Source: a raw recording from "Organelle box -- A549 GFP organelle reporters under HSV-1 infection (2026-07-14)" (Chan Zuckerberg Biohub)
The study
Live A549 human lung adenocarcinoma cells, each well carrying one of six GFP-tagged organelle markers, are left uninfected or given mCherry-tagged herpes simplex virus 1 (HSV-1) at MOI 3 and imaged every 3 h on a spinning-disk confocal. For this marker there are 32 infected fields (wells C1, D1) and 16 uninfected fields (A1, B1).

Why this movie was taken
It is one of many fields in a collection pairing organelle reporters with virus, nuclear and label-free signals, with uninfected controls; it was not chosen for any event. Top left: GFP-tagged NCLN, an endoplasmic reticulum marker (maximum projection, perhaps not full cell depth). Top right: label-free phase, one plane. Bottom left: viral mCherry, which fills infected cells, one plane. Bottom right: Hoechst (DNA), one plane. Six frames, at 0, 3, 6, 9, 12 and 15 h after virus addition; 0.351 µm per pixel. Contrast is fixed, fluorescence has gamma 0.7, and bright parts can saturate. Bleaching, drift and focus are uncorrected. Cells can move, divide or detach unseen between frames.

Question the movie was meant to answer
What, if anything, changes over 15 h in the NCLN reporter, cell shape, nuclei and viral signal, and does it differ from uninfected fields?

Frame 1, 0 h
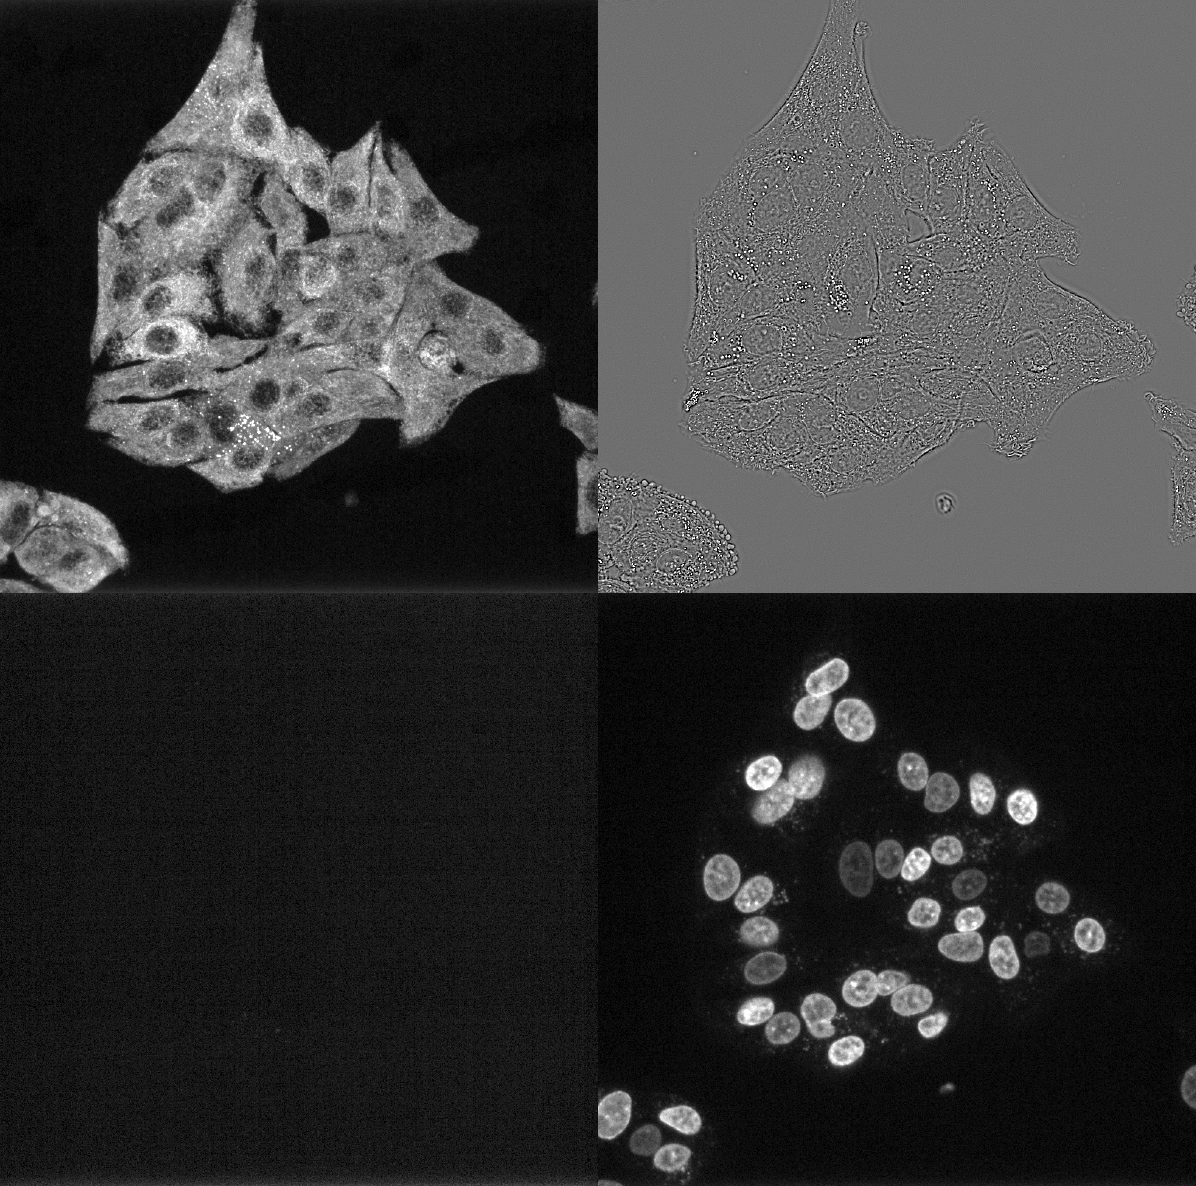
These A549 cells are lung carcinoma epithelial cells that grow as cohesive islands, and this field belongs to an infected well. GFP-tagged NCLN (nicalin) reports the endoplasmic reticulum: with TMEM147 and NOMO it joins a translocon that serves proteins crossing the membrane many times, while single-pass proteins tested without it were made normally (PMC7505659). HSV-1 needs the ER for its envelope glycoproteins, but most of those cross the membrane once, so only multipass viral proteins such as gK and UL20 are likely clients of NCLN itself. After the virus fuses with the cell, capsids travel to nuclear pores and release DNA, which is transcribed and replicated in the nucleus. The experiment asks whether this takeover reshapes the ER, nuclei and adhesion, with mCherry marking cells that express viral genes.

At 0 h the island looks essentially uninfected. No cell has diffuse mCherry, as expected before viral protein can be made and the fluorophore matures; this does not tell us whether virions have bound. NCLN fills the cytoplasm as a fine mesh, densest around some nuclei and excluded from their interiors, and its level varies between cells. One cell near the island's lower edge carries bright puncta in the NCLN signal, and two of them also glow faintly in the mCherry signal, which favours autofluorescent lysosomal material over NCLN or virus. The cells are flat, with spread margins and granular cytoplasm; one rounded, NCLN-bright body in the rightmost lobe may be a dying or engulfed cell. Most nuclei are smooth ovals with textured chromatin, without obvious mitoses.

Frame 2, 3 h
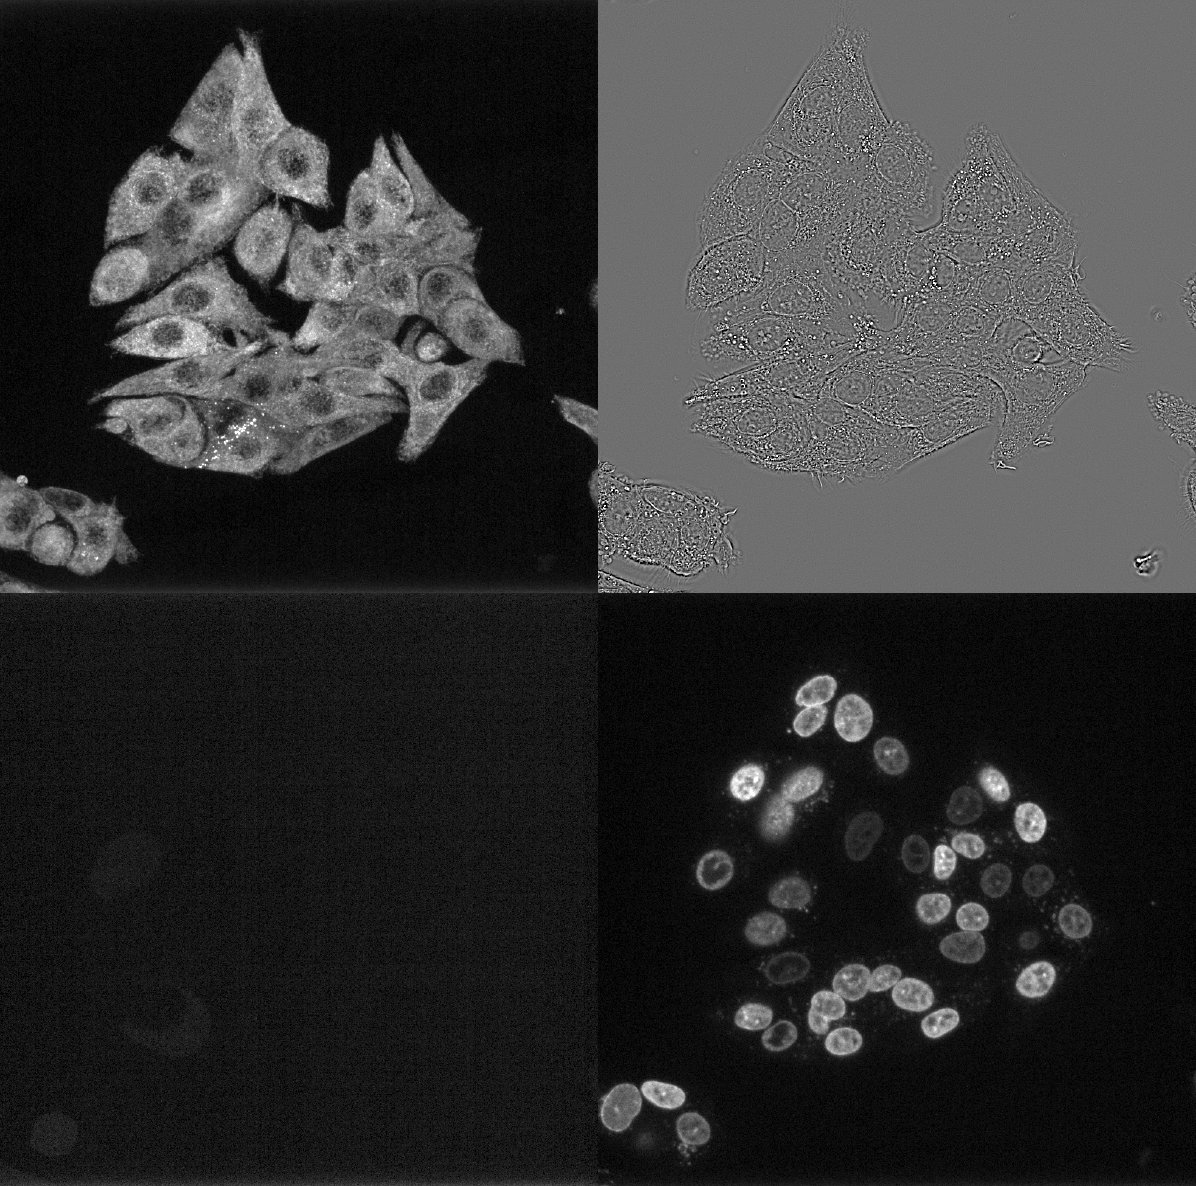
The virus has begun expressing its genes in a few cells, while many cells across the island pull in their margins. Faint mCherry now marks about three: one at the island's left edge, a crescent-shaped cell at its lower left that curves around a neighbour, and a rounded cell in the adjacent cluster. Such uneven onset probably reflects differences in viral dose and cell state; dark cells may still be infected.

The left-edge cell has become compact, and NCLN now overlies its nucleus, probably because thicker cytoplasm projects over it rather than because ER enters it. Its DNA has shifted to a peripheral rim around a darker centre, as has a nucleus in the crescent-shaped cell. In other HSV-1 infections, growing replication compartments push chromatin outward like this, from about 4 h in Vero cells (PMC6832731).

mCherry-negative cells also narrow, opening gaps within the island, and the area the cells cover falls by about a tenth. In two uninfected fields it grows by 10 to 13% over the same 3 h, so handling or ordinary motility alone is an unlikely cause; the dark cells are probably responding to virus whose reporter is not yet visible, or to retracting neighbours. NCLN remains a diffuse mesh, without clear ER reorganization. The rounded body in the right lobe now sits within a clear space, as expected for either an engulfed cell or a dying one that neighbours are drawing away from.

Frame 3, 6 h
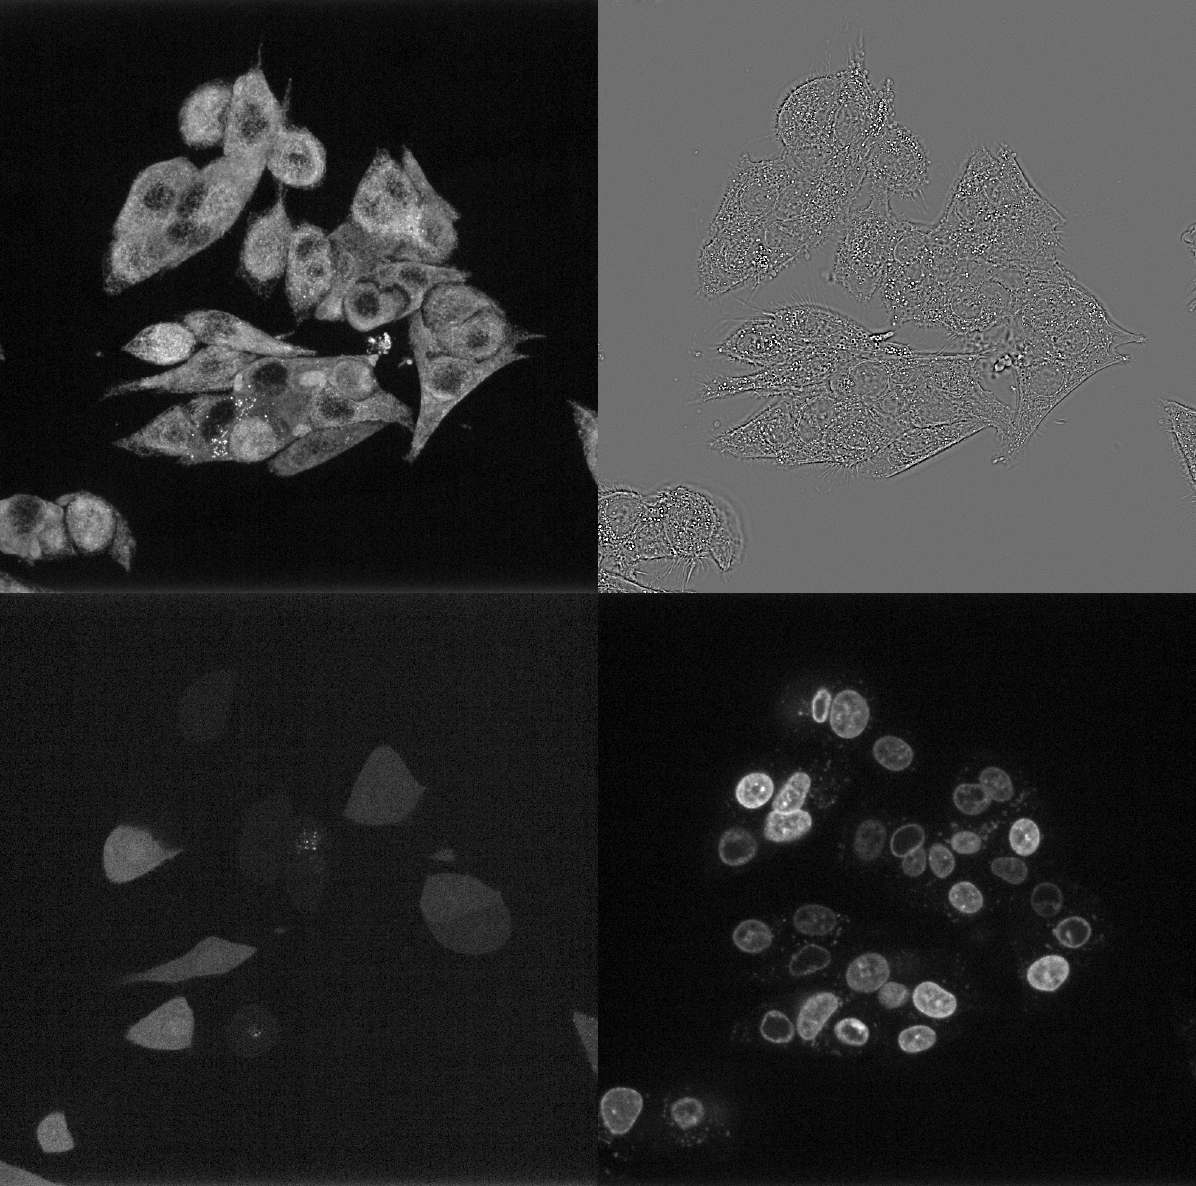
HSV-1 gene expression is now spreading and intensifying through the population. The early mCherry-positive cells are brighter, and about six more are clearly positive, including an upper-right cell and a pair in the right lobe; several others are faint. By 6 h this fits staggered starts from the original inoculum better than a second round of infection, since new virions usually take longer. In a faint central cell with two nuclei, small mCherry foci have appeared, and they lie inside the nucleus that already has a DNA rim, so they are probably viral protein collecting in the nucleus.

More nuclei now have a thin DNA rim around a dim interior, mostly in mCherry-positive cells. One in a faint, rounded cell at the island's top also looks small and narrow, perhaps because the cell has lifted it partly out of the imaged plane. The rims probably reflect replication compartments displacing host chromatin, and in faint cells this may precede strong reporter build-up.

Adhesion is weakening: the former crescent cell has retracted into a compact wedge, gaps split the island into lobes, and the covered area is down by almost a third, whereas uninfected fields have spread by about a fifth. Breaking of cell contacts is part of the known HSV-1 cytopathic effect (PMC10317221). Many negative cells stay flat. NCLN looks denser in rounded cells, probably from thickness, with no clear ER remodelling. The right lobe's rounded body is gone and bright fragments lie in the nearby gap, which fits a dying cell breaking up.

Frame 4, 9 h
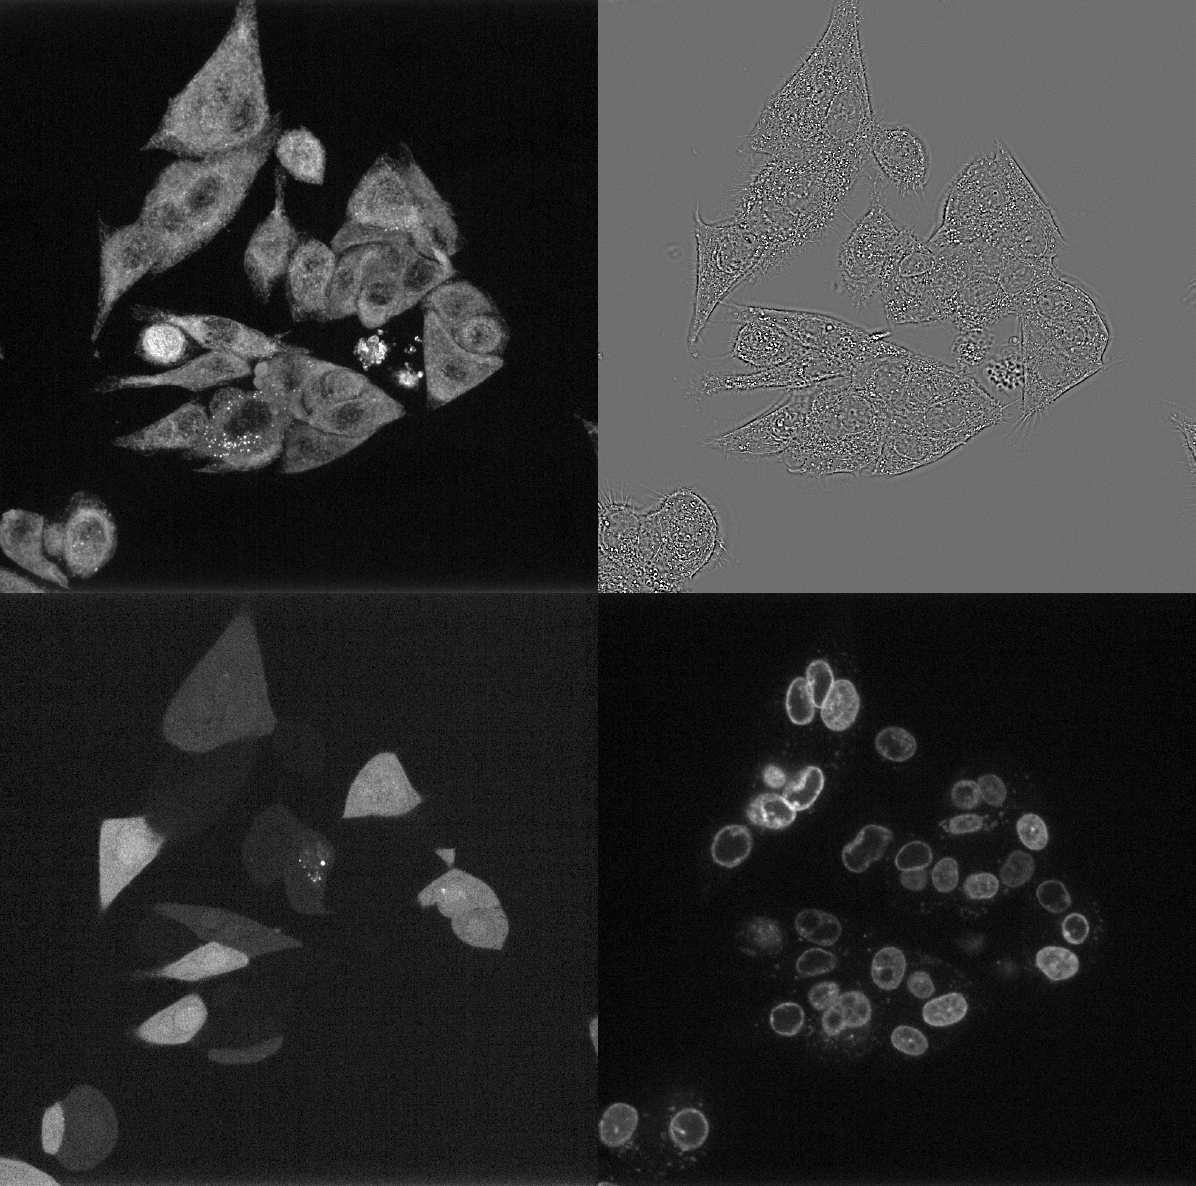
HSV-1 infection is advancing through more of the island. Early mCherry-positive cells are brighter, and at least four others have clearly gained signal, including a large cell at the top and a dimmer one in the lower-left part of the island. mCherry now looks enriched over some nuclei, notably in the left-edge cell.

More nuclei have lost internal texture and keep a thin DNA rim, and the left-edge nucleus looks larger, probably from expanding replication compartments. Rims also appear in very faint upper-left cells, supporting the idea that chromatin displacement can precede strong reporter build-up, while several lower-right nuclei stay textured. In the central binucleate cell, mCherry foci now lie in both nuclei, one rimmed and one still textured.

Shape does not move one way: the top and left-edge cells have spread into angular forms. Near-uniform mCherry covers three nuclei at the top, where a faint cell adjoined a negative one. The third nucleus, textured and in focus, carries as much mCherry as the surrounding cytoplasm, which favours fusion over a dark cell lying in the way, though one plane cannot exclude overlap.

NCLN remains diffuse, and the NCLN-punctate cell keeps its old puncta. A cell that is barely above background in mCherry has rounded up and turned NCLN-bright; its DNA is blurred, probably because rounding lifts the nucleus out of the imaged plane. NCLN-bright debris has increased in the gap near the right lobe, suggesting cell death whose cause is unclear.

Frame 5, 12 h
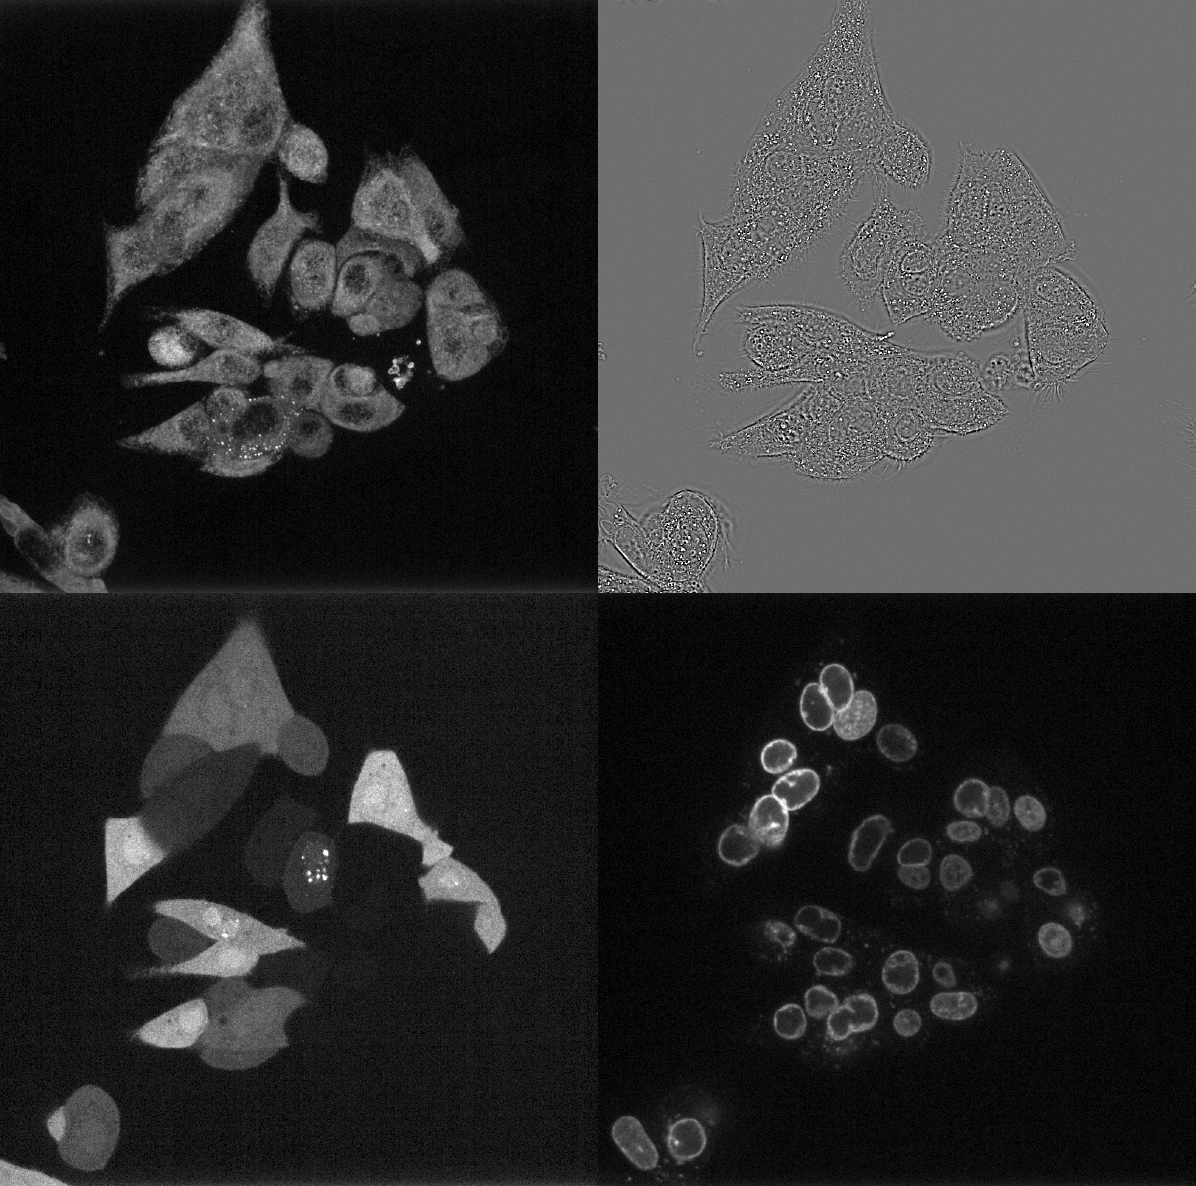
HSV-1 gene expression now reaches most of the island, and late-starting cells are catching up. The upper spindle cell on the island's left has brightened strongly, the small round cell beside the top cell has turned clearly positive, and the large cell carrying NCLN puncta now clearly expresses mCherry too. Signals are stepped between neighbours, probably reflecting different start times or doses; by now some could be second-round infections.

The rounded, NCLN-bright cell beside the spindle cells has gained mCherry and its nucleus is partly back in view, so it is alive and infected. At the top, uniform mCherry still covers two rimmed nuclei and one textured nucleus, with nearly equal signal over all three, so late fusion remains likelier than overlap, though sharp steps to adjacent cells argue against wider mixing. The upper-right cell has drawn out a process that reaches the right lobe, yet the two still differ in mCherry.

Left-side nuclei are now mostly hollow rims, consistent with advancing replication compartments. The mCherry foci in the central binucleate cell are larger and all lie within its two nuclei, so they are nuclear inclusions, probably aggregating viral protein, rather than lysosomes. Cells with little mCherry in the centre also round up and separate, while NCLN stays diffuse, without clear ER collapse.

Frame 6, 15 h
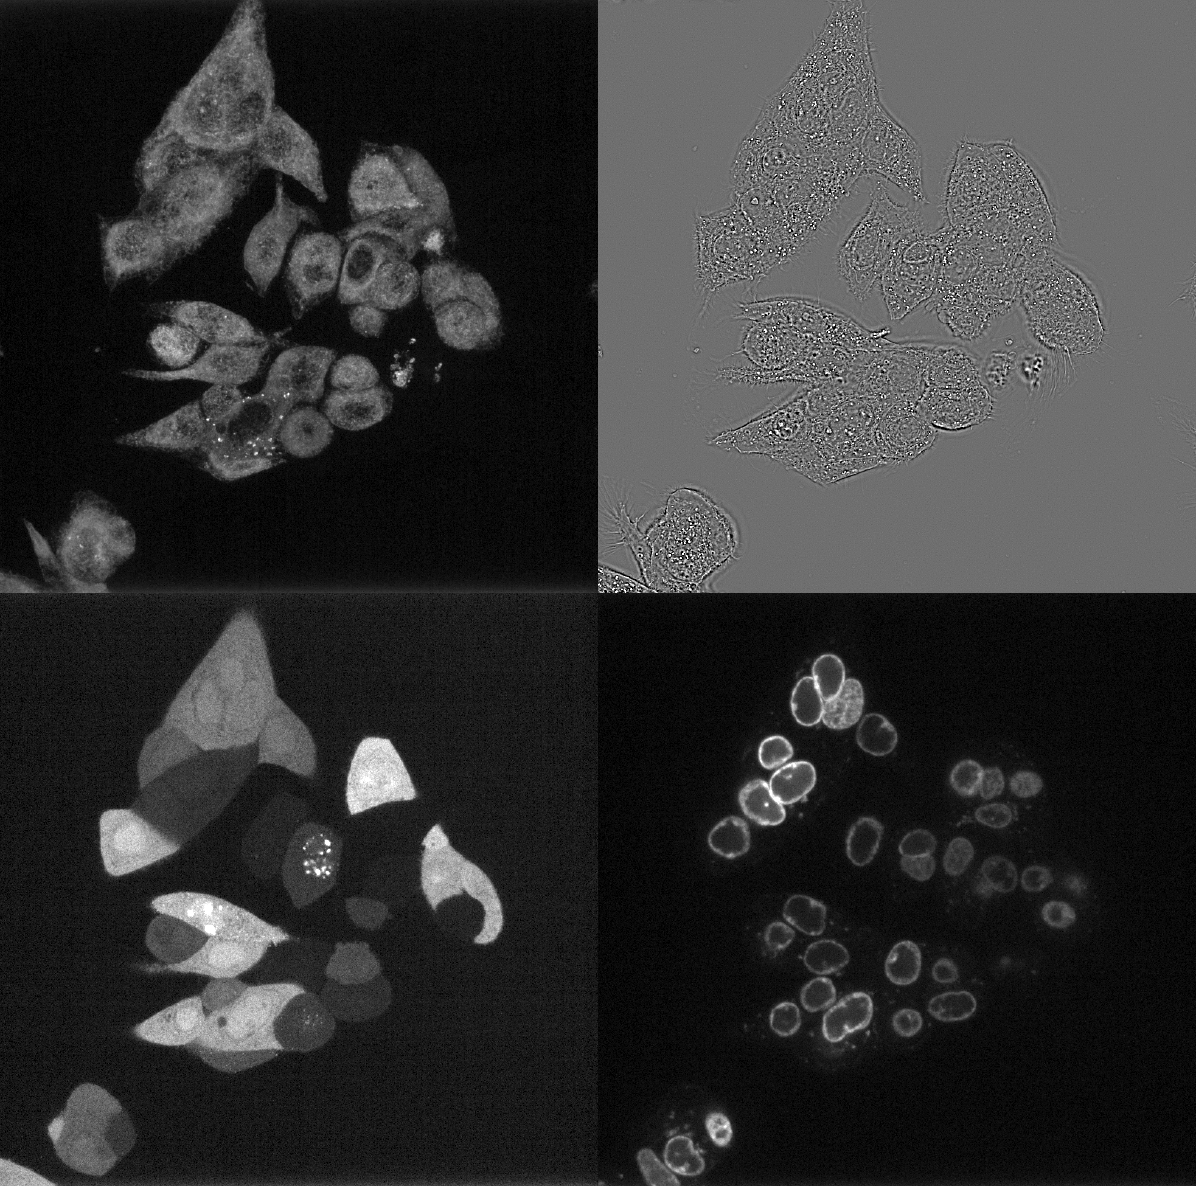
HSV-1 gene expression is now reaching the last mostly dark part of the island. Several rounded lower-right cells, at or near background at 12 h, have gained weak mCherry, and some nuclei there show clearer DNA rims. Their lateness fits second-round infection, though slow primary infection remains possible. The large NCLN-punctate cell has brightened to match its wedge-shaped neighbour, with mCherry enriched over a bilobed nucleus, so its expression rose much faster than in the central dim cells. About three quarters of nuclei are now rimmed, against no more than a tenth in uninfected fields.

Shapes still diverge: the upper-right cell has lost its tail and the left-edge cell has rounded, while the small cell beside the top cell has spread. mCherry covers all three top nuclei, one still textured, favouring a shared cytoplasm without proving fusion. A small, bright nucleus with dark holes in the separate lower-left cluster lies in a dim mCherry cell; it may be dying, or may be a strongly stained nucleus back in focus with early replication compartments.

NCLN remains diffuse, arguing against gross ER collapse, but the reporter has changed. Its signal per cell area is down by about 43% since 0 h, more than the 13 to 29% in uninfected fields, although the cells have contracted. Bleaching therefore explains only part; host shutoff, which in fibroblasts removes about 30% of cellular mRNA per hour (PMC7925104), could add to it. The dark nuclear hollow in the NCLN signal has also nearly filled, probably because rounded cells project ER over the nucleus.

